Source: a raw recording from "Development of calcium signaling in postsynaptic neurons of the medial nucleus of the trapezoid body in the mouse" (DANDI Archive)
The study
The medial nucleus of the trapezoid body (MNTB) is a relay of glycinergic neurons in the auditory brainstem, each driven by a giant glutamatergic synapse, the calyx of Held. The authors imaged calcium in slices from mice aged one day to three weeks (hearing starts at about day 12) while giving receptor agonists or trains of electrical stimuli.

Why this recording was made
It is one of many in the collection, not chosen for what it shows, and may be uneventful. It is from a postnatal day 21 mouse (sex not recorded), with electrical stimulation at 10 and 100 Hz; stimulus times are not stored. Left: widefield GCaMP fluorescence (brighter when calcium rises), fixed contrast, not corrected for bleaching or motion. Right: dF/F against each pixel's running 40 s median after removing a linear trend, lightly smoothed, black -1.4% to white +4.1%, dark grey no change; slow or sustained changes are largely removed. Paired light and dark edges there suggest tissue movement; horizontal bands or uniform shifts may be optical. 97 frames, about 2 s apart, 0 to 192.4 s: every second raw frame from 31-223 of 240, pixels binned 4x4, so faster events may be missed. Scale not recorded; the view may be rotated or mirrored.

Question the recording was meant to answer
Does calcium in MNTB cells change during electrical stimulation at this age, and if so, in which cells and when?

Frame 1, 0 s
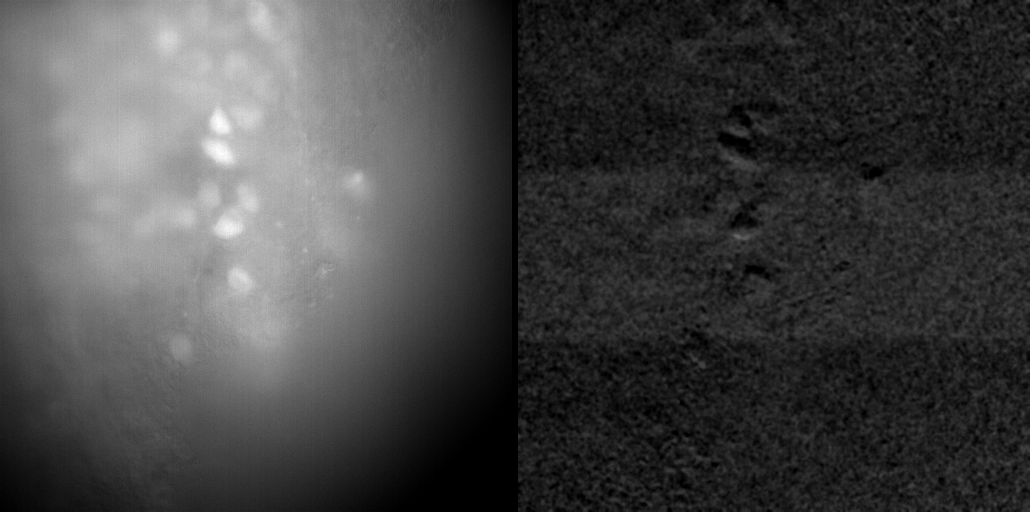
The MNTB's principal neurons are round, glycinergic relay cells, each driven by a single calyx of Held that wraps its soma and releases enough glutamate to fire it almost one-for-one. Their GCaMP reports calcium entering the postsynaptic cell, through voltage-gated channels during spikes and through glutamate receptors, with possible release from internal stores. By three weeks, well after hearing onset, other work describes brief AMPA currents, reduced NMDA receptors, strong potassium currents and very short spikes. Each spike therefore probably admits little calcium, and clearance may keep pace at 10 Hz; a 100 Hz train should load the cell more. The experiment asks whether and where such accumulation occurs, which also depends on whether each cell's input axon survived slicing and was recruited.

At present the neurons show no convincing calcium response. A loose column of compact somata stands out above dimmer, blurred cells lying deeper, but steady brightness could reflect indicator expression, focus, or raised resting calcium in a stressed cell. In dF/F, the brightest somata carry paired edges rather than whole-cell increases, so the slice is probably slightly displaced relative to its running baseline; the broad horizontal bands ignore cell boundaries and are probably optical.

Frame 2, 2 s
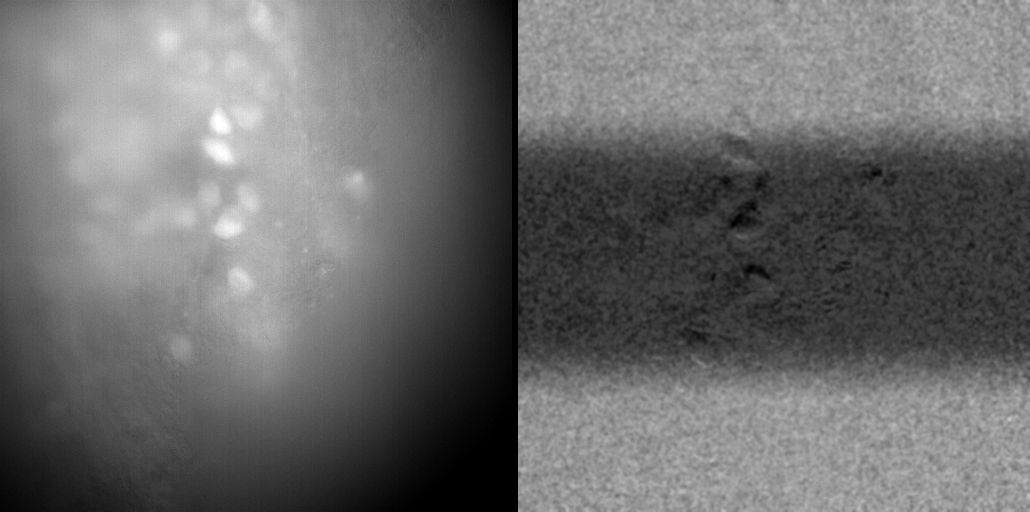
The MNTB neurons still show no calcium response that can be assigned to a cell. Signal rises by roughly 2% across the upper and lower parts of the field, but equally over somata, neuropil and nearly cell-free tissue, with straight boundaries that cut across the nucleus. Calcium entry driven by calyces would instead follow individual somata whose input axons were recruited, so this is most likely a fluctuation in illumination or camera readout.

Within the unaffected middle zone, the brighter neurons keep the same dark-above, light-below edges as before. That supports a small, persistent displacement of the slice rather than calcium falling on one side of each soma and rising on the other. No principal cell brightens as a whole there. Weak responses in cells beneath the bright bands could be masked, and brief transients could fall between samples, so this interval cannot establish whether the neurons were stimulated or silent.

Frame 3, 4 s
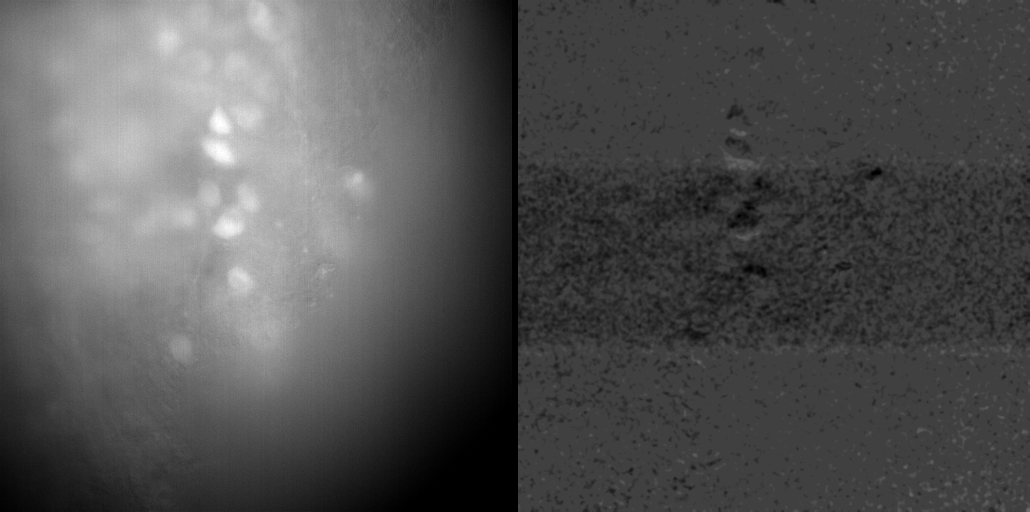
The MNTB neurons remain without a detectable calcium response. The roughly 2% rise above and below the middle zone has gone within one sample, leaving somata and nearly cell-free tissue near baseline together. Calcium clearance would vary between cells with their load, buffering and pumps, so this shared, straight-edged reversal strengthens the optical explanation.

The neurons that lay under the upper band can now be judged: the two bright upper somata show only thin dark and light edges, with no whole-cell elevation left behind. A large, slowly clearing calcium load there is therefore unlikely, although a small or brief transient could already have decayed. The lower bright somata keep their dark upper margins, one with a light rim beneath, consistent with the same small slice displacement. The slight dimming of the middle zone crosses cells and neuropil alike, so it does not indicate falling calcium in the principal neurons.

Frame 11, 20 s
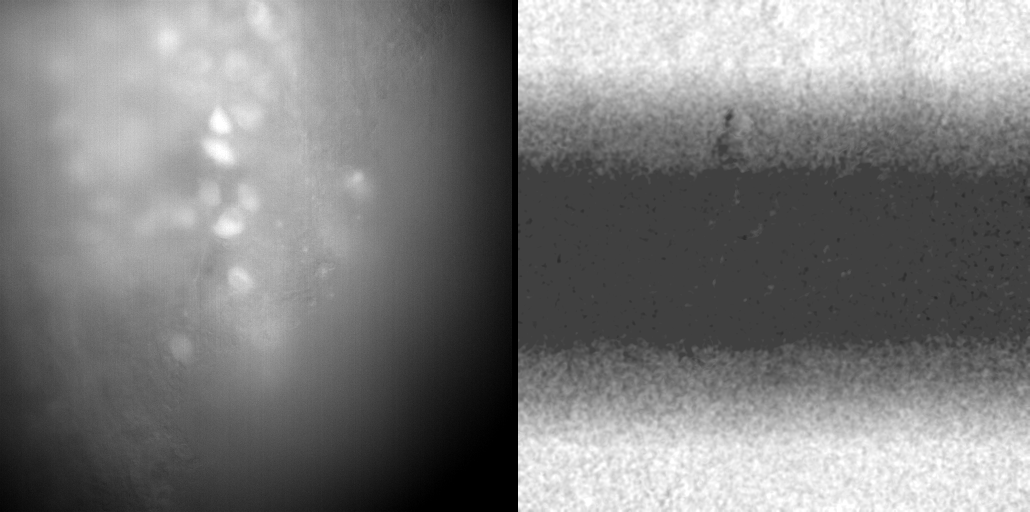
The MNTB principal neurons still show no calcium response that separates from the shared background. Between 6 and 20 s the upper and lower zones dim, rise briefly, dim again and finally exceed 4% in places, while the middle zone varies much less. Somata, neuropil and nearly cell-free tissue change together, in near-mirror fashion about the middle of the field. Synaptic drive would not produce that geometry; exposure or readout timing against a varying light source probably would.

The middle-zone neurons offer the cleanest test now: they lie at baseline with no whole-soma signal, so these cells hold no obvious calcium load above their recent level. The earlier dark-above, light-below edges have faded because the slice crept upward by about 2% of a soma's width between 4 and 12 s and then held. The two bright upper somata now have dark left margins with lighter tissue to the right, which fits a small shift to the right. The slice therefore drifts, changing direction over seconds. Neurons beneath the saturated bands cannot be judged in dF/F, and brief transients may still be missed.

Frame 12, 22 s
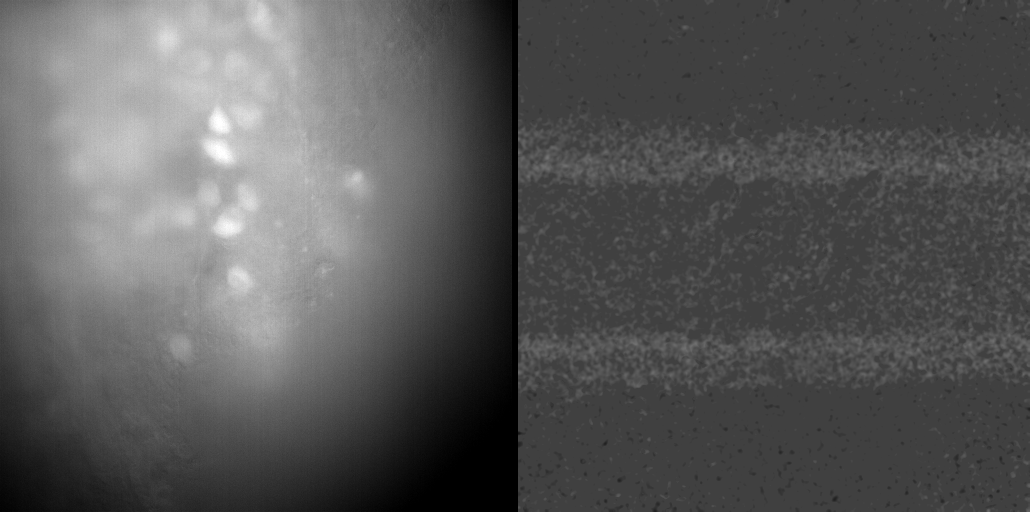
The MNTB principal neurons are at rest as far as this indicator can show, and almost the whole nucleus can be judged at once. The rise of more than 4% above and below the middle zone has gone within one sample, leaving only faint strips about 1% bright that cross somata, neuropil and cell-free tissue alike. No soma in the column, including those previously hidden under the upper band, stays elevated.

That argues against a sustained calcium load like the one a long 100 Hz train might leave, if clearance were slower than entry. It does not exclude a small transient pumped out, buffered or taken up by mitochondria within 2 s, nor a train not yet delivered. The dark and light margins on the two bright upper somata have also largely gone, so the slice has probably moved back near its baseline position, which supports reversible drift.

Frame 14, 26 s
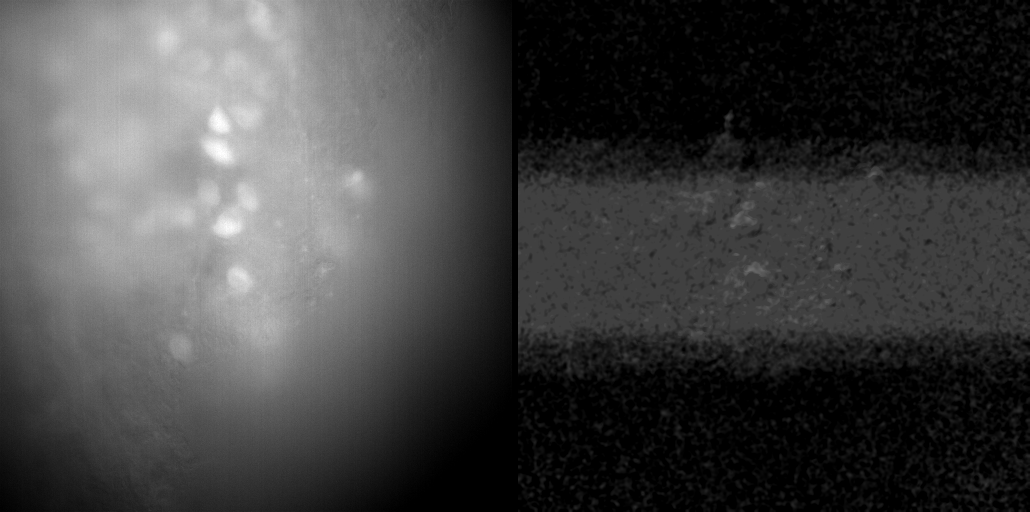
The MNTB principal neurons still show no convincing calcium response, though the slice is moving again. From 24 to 26 s, light patches of roughly 1% strengthen on the upper margins of the two lower bright somata. The two bright upper somata are lighter on their left and darker on their right, and the isolated bright structures beside the column also gain light upper edges.

Spike-driven calcium should spread through each small round soma within the sampling interval, so one-sided signals shared in direction by separate objects point to a shift up and to the left. These polarities oppose the earlier ones, so the slice has probably drifted past its baseline position. A weak calcium rise added to this shift cannot be ruled out.

The outer zones fall below -1.4% in somata, neuropil and cell-free tissue alike, almost certainly an optical change rather than calcium clearance. Small responses in neurons there would be hidden.

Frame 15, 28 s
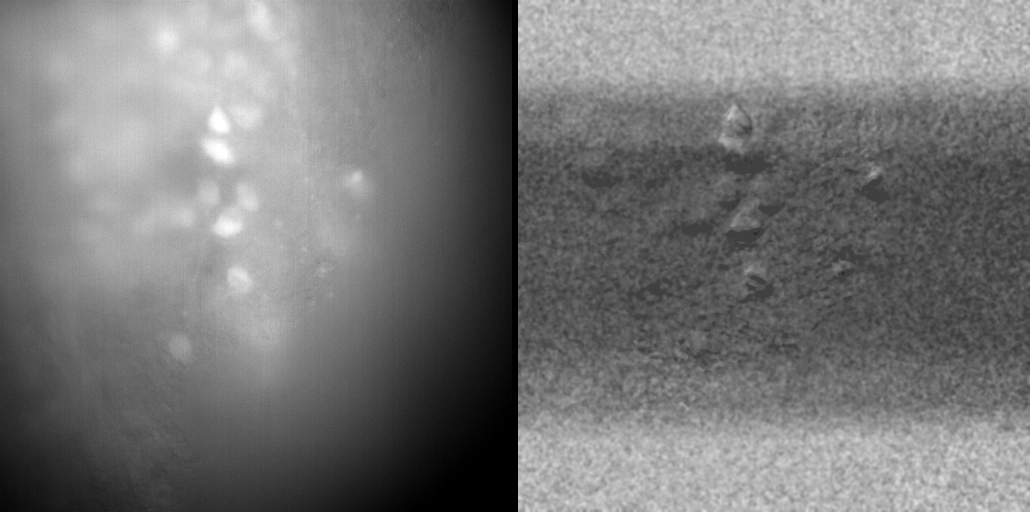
The MNTB principal neurons still give no calcium response I would accept, and the paired edges on them have strengthened. The upper parts of the lower bright somata are lighter and their lower margins darker than the surrounding tissue. The isolated bright structure beside the column shows the same pairing, and dimmer, deeper cells have dark patches nearby. Calcium entering separate neurons would not favour the same side of each, so displacement of the whole slice remains the best explanation. The slice itself moves little in this sample: it holds the raised position reached by 26 s and slips only slightly further left, so the stronger edges probably reflect the changing baseline they are measured against.

The uppermost bright soma is the least clear case: its outline is light on both sides and its centre is nearer the surrounding level. A whole-soma calcium rise should fill the centre too, so slight defocus added to the displacement is more likely, though a small response cannot be excluded.

The outer zones swing from below -1.4% to about +2% within one sample across cells and cell-free tissue alike, again optical rather than recruitment of the nucleus by its calyces.

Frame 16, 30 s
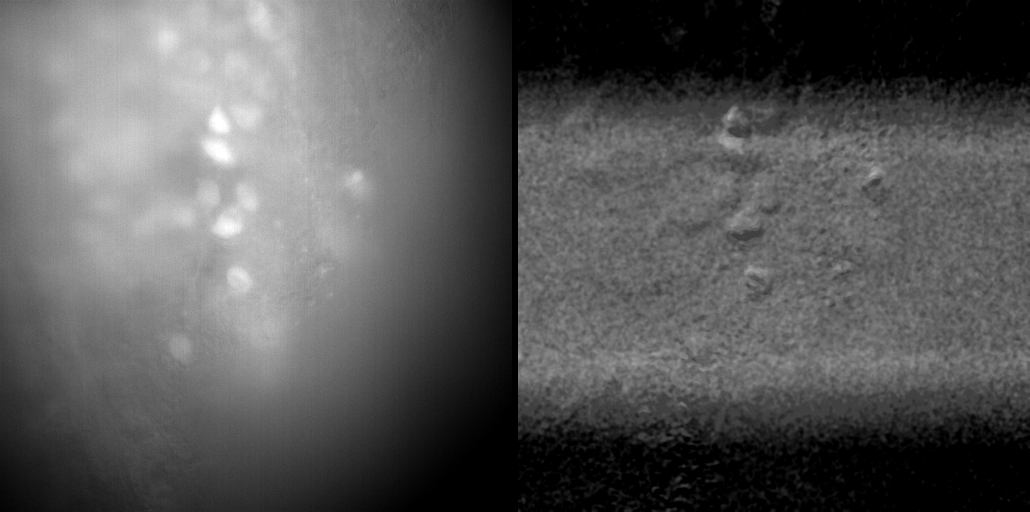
The MNTB principal neurons still show no calcium response that stands apart from the tissue around them. The middle zone rises by roughly 1%, but somata, neuropil and cell-free tissue share the change. The outer zones again fall below -1.4%, hiding any small response there, so this is another optical swing rather than synaptic loading in one region and clearance in another.

The lower bright somata and the isolated structure beside the column keep light upper and dark lower margins, so the slice remains displaced in the same direction, with no clear further growth. The uppermost bright soma now has a light top and a dark patch toward its lower right, while the light area below matches the upper margin of the neighbouring bright soma. That weakens my earlier suggestion of defocus or a possible small response: two adjacent cells shifting together explain it better. A transient cleared between samples would still be missed.

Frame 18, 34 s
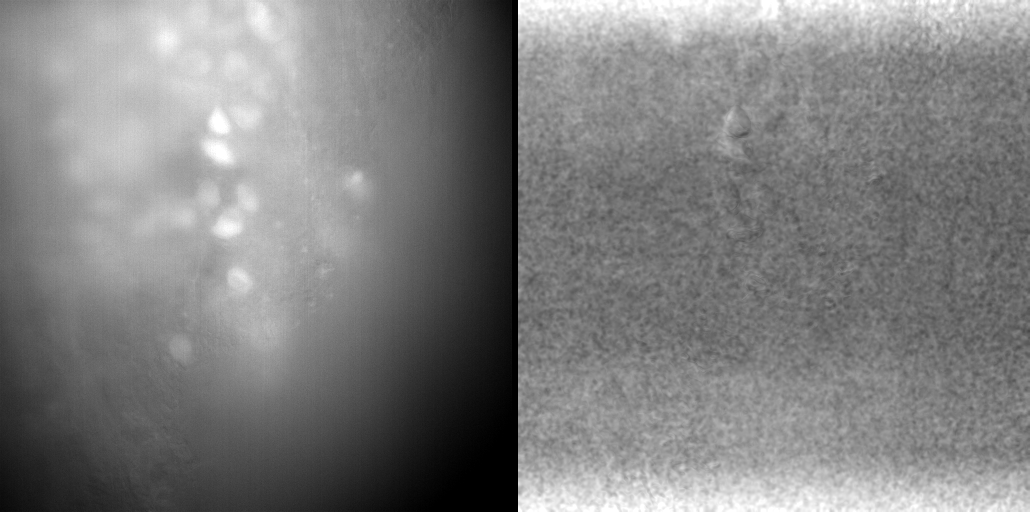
The MNTB principal neurons still show no secure calcium response, but the upper cells now deserve a closer look. At 32 s the lower bright somata kept their light upper and dark lower margins. By 34 s these had nearly vanished, leaving the cells at the level of nearby tissue. The slice has therefore probably slipped back within one sample, with no sustained load evident in those neurons.

The two upper bright somata keep a faint lighter signal, mainly along the left side of the uppermost cell and the lower-left of its neighbour. Two other bright somata nearer the top also look slightly lighter than their surroundings. A small calcium rise in a few recruited cells is possible, but residual displacement is likelier for the close pair, and near-saturation weakens the topmost comparison.

The outer zones deepened below -1.4%, then brightened across cells and cell-free tissue together, again optically rather than synaptically.

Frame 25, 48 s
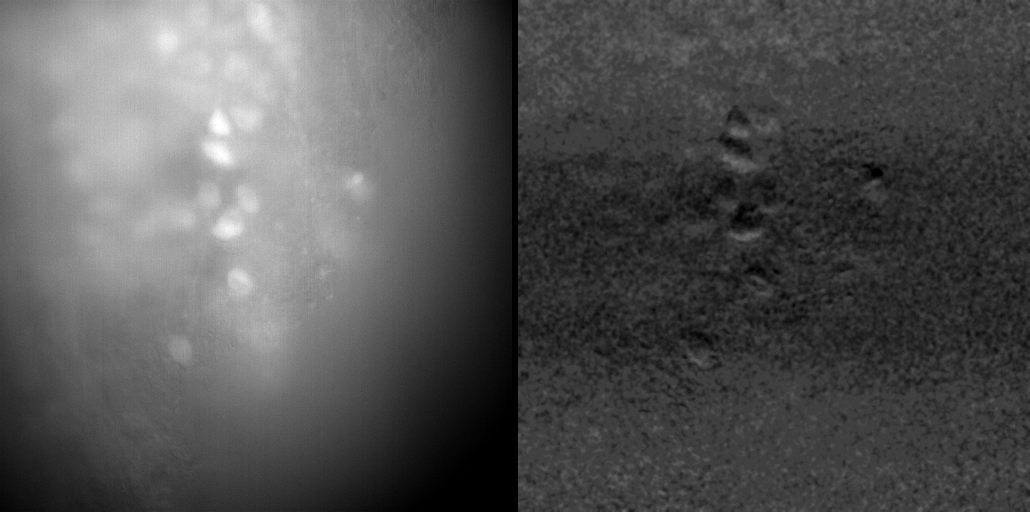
The MNTB principal neurons still show no convincing calcium response; the slice itself moves. Through 40 s the lower bright somata stay at the level of surrounding tissue, while the close upper pair keeps only the faint, one-sided signal seen earlier. By 44 s dark patches appear on the upper parts of several lower cells, and by 48 s dark upper and light lower margins mark both close upper somata, the lower bright cells, the lowest dim soma and the isolated structure beside the column.

Fine texture away from the somata shifts too, so the tissue has probably moved downward over several seconds, opposite to the displacement at 26-32 s. At 44 s dark patches outweigh light ones, so slight defocus may contribute. Calcium clearance would instead dim whole somata, without matching light rims.

The middle zone also falls below baseline across cells and neuropil, which is probably optical. A small response in the upper pair remains possible, but no soma fills uniformly.

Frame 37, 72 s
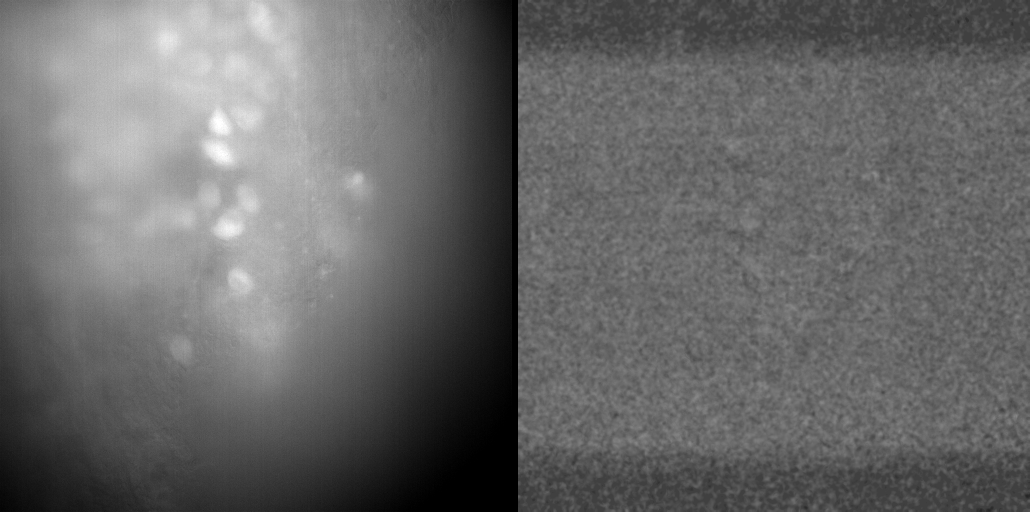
The MNTB principal neurons come closest yet to a whole-soma signal, but still give no secure calcium response. The dark-above, light-below margins fade from 52 s and are nearly gone by 60 s. The slice rises only slightly by 54 s and then holds, so much of that fading is the running baseline catching up with the new position. At 64 s the lower bright soma and the cell below it are lighter across most of their area, as a small calcium rise would make them. However, the lower bright soma has a dark lower rim, the isolated structure beside the column lightens too, and every structure jumps upward together by about 2% of a soma's width between 62 and 64 s. With that shift allowed for, the lower bright soma shows no rise of its own and the cell below it little more than 0.1%, so displacement explains the signal.

By 72 s only a faint light patch remains on the lower bright soma, barely above the noise. A weak, slowly cleared load in that cell is unlikely, and the 100 Hz train gives no obvious nucleus-wide accumulation if it was delivered here. The middle zone's climb from about -1% to +1% includes cell-free tissue, so it is probably optical.

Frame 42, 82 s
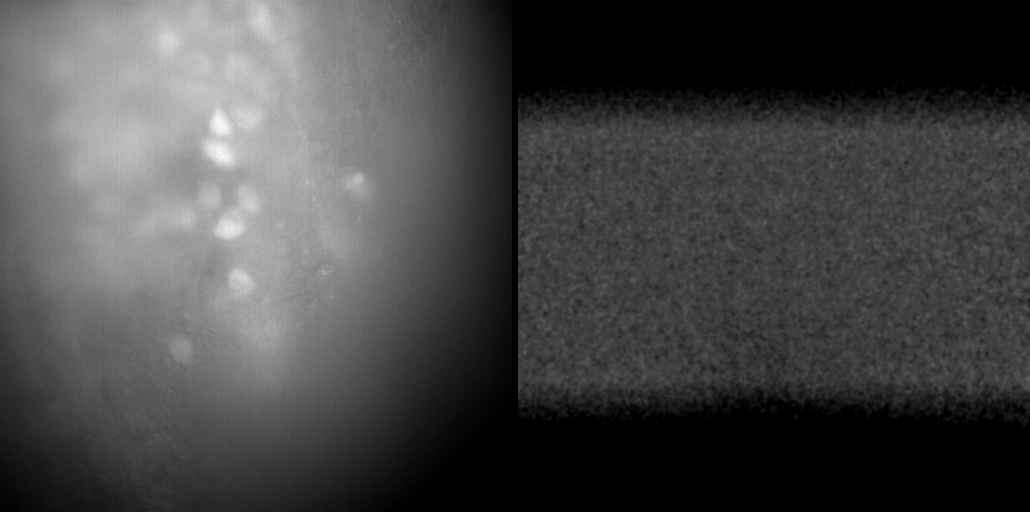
The MNTB principal neurons return to a state with no measurable calcium signal of their own. The faint light patch on the lower bright soma is still just visible at 74 s with a dark edge beneath, but is gone by 76 s. Faint dark traces then run along the column, without filling any soma, and fade by 78-80 s. Small slice movement therefore explains the patch better than calcium entry and clearance.

The middle zone falls from about +1% to slightly below baseline and recovers by 82 s, in cells and cell-free tissue alike. A diffuse, slightly darker area appears below the column at 78-80 s in dF/F. The fluorescence itself drops there by only about 0.1% relative to the tissue on either side, so most of this darkening may come from the running baseline, which also draws on later samples. It has no cell outline and gives no good evidence of falling calcium. At 82 s the outer zones drop below -1.4%, hiding neurons there in dF/F; the visible somata match their surroundings, showing no accumulated load.

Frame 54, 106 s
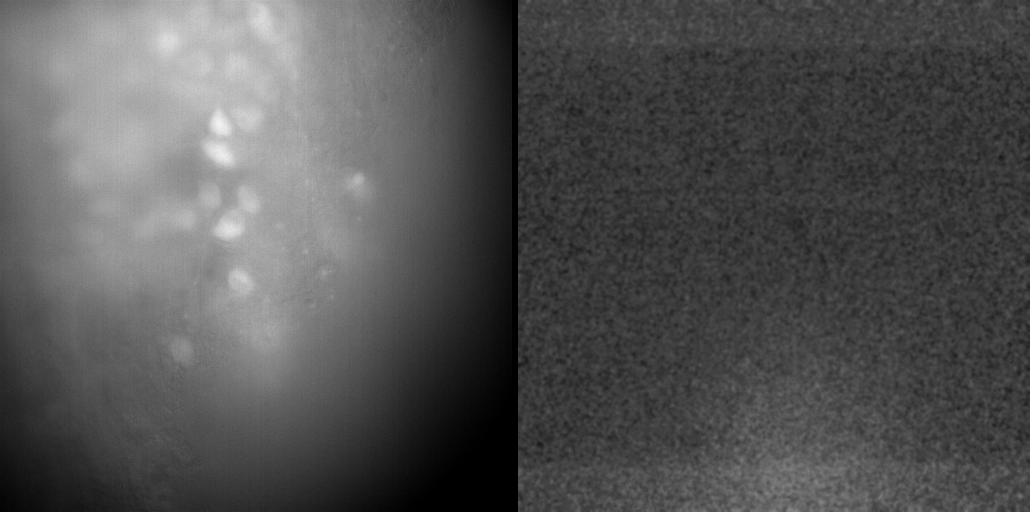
The MNTB principal neurons remain without a detectable calcium response, and with the outer zones much less disturbed from 86 s, somata throughout the column can be judged at most sampled moments. None separates from its surroundings as a whole cell or shows paired edges, so the slice is also fairly stable. There is no sign of a lasting calcium load, but brief transients could still be missed.

Beyond the lower end of the column, dim tissue without resolved somata behaves differently. Its fluorescence is nearly steady until 92 s, starts to rise at 94 s relative to the tissue on either side, and reaches about 1.4% by 104 s, strongest at the edge of the view and fading toward the lowest somata. The darkening in dF/F at 78-94 s is therefore largely made by the running baseline, which already includes this rise. The rise outlasts frame-to-frame flicker, but is broad, smooth, takes about 10 s and ignores cell outlines, unlike recruitment of individual calyces. Slow calcium entry in deep neuropil or in glia, if they express GCaMP, would look like this; so would a change in background light or focus, to which dim tissue is sensitive. The somata above do not take part.

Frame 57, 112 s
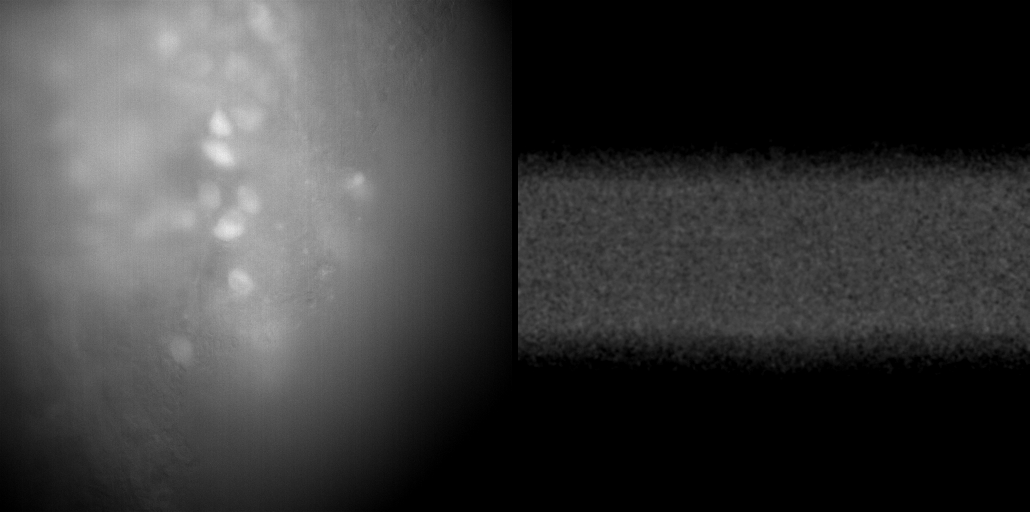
The MNTB principal neurons still show no detectable calcium response, and no soma in the column separates from its surroundings as a whole cell or as paired edges. At 108 s a rise of less than 1% reaches somata, neuropil and cell-free tissue together and largely reverses by 110 s, so it is probably optical rather than synaptic recruitment of the nucleus.

The diffuse signal beyond the lower end of the column holds close to its peak through 112 s when compared with the tissue on either side, still without a cell outline. A load that barely declines over several seconds would suit slow calcium handling in glia or neuropil, but equally a lasting shift in background light or focus.

By 112 s the outer zones fall below -1.4% across cells and cell-free tissue, hiding the upper neurons and that diffuse area in dF/F. Only the lower bright somata and the cell below them can be judged there. They match nearby tissue, arguing against a retained calcium load but not against a brief transient.

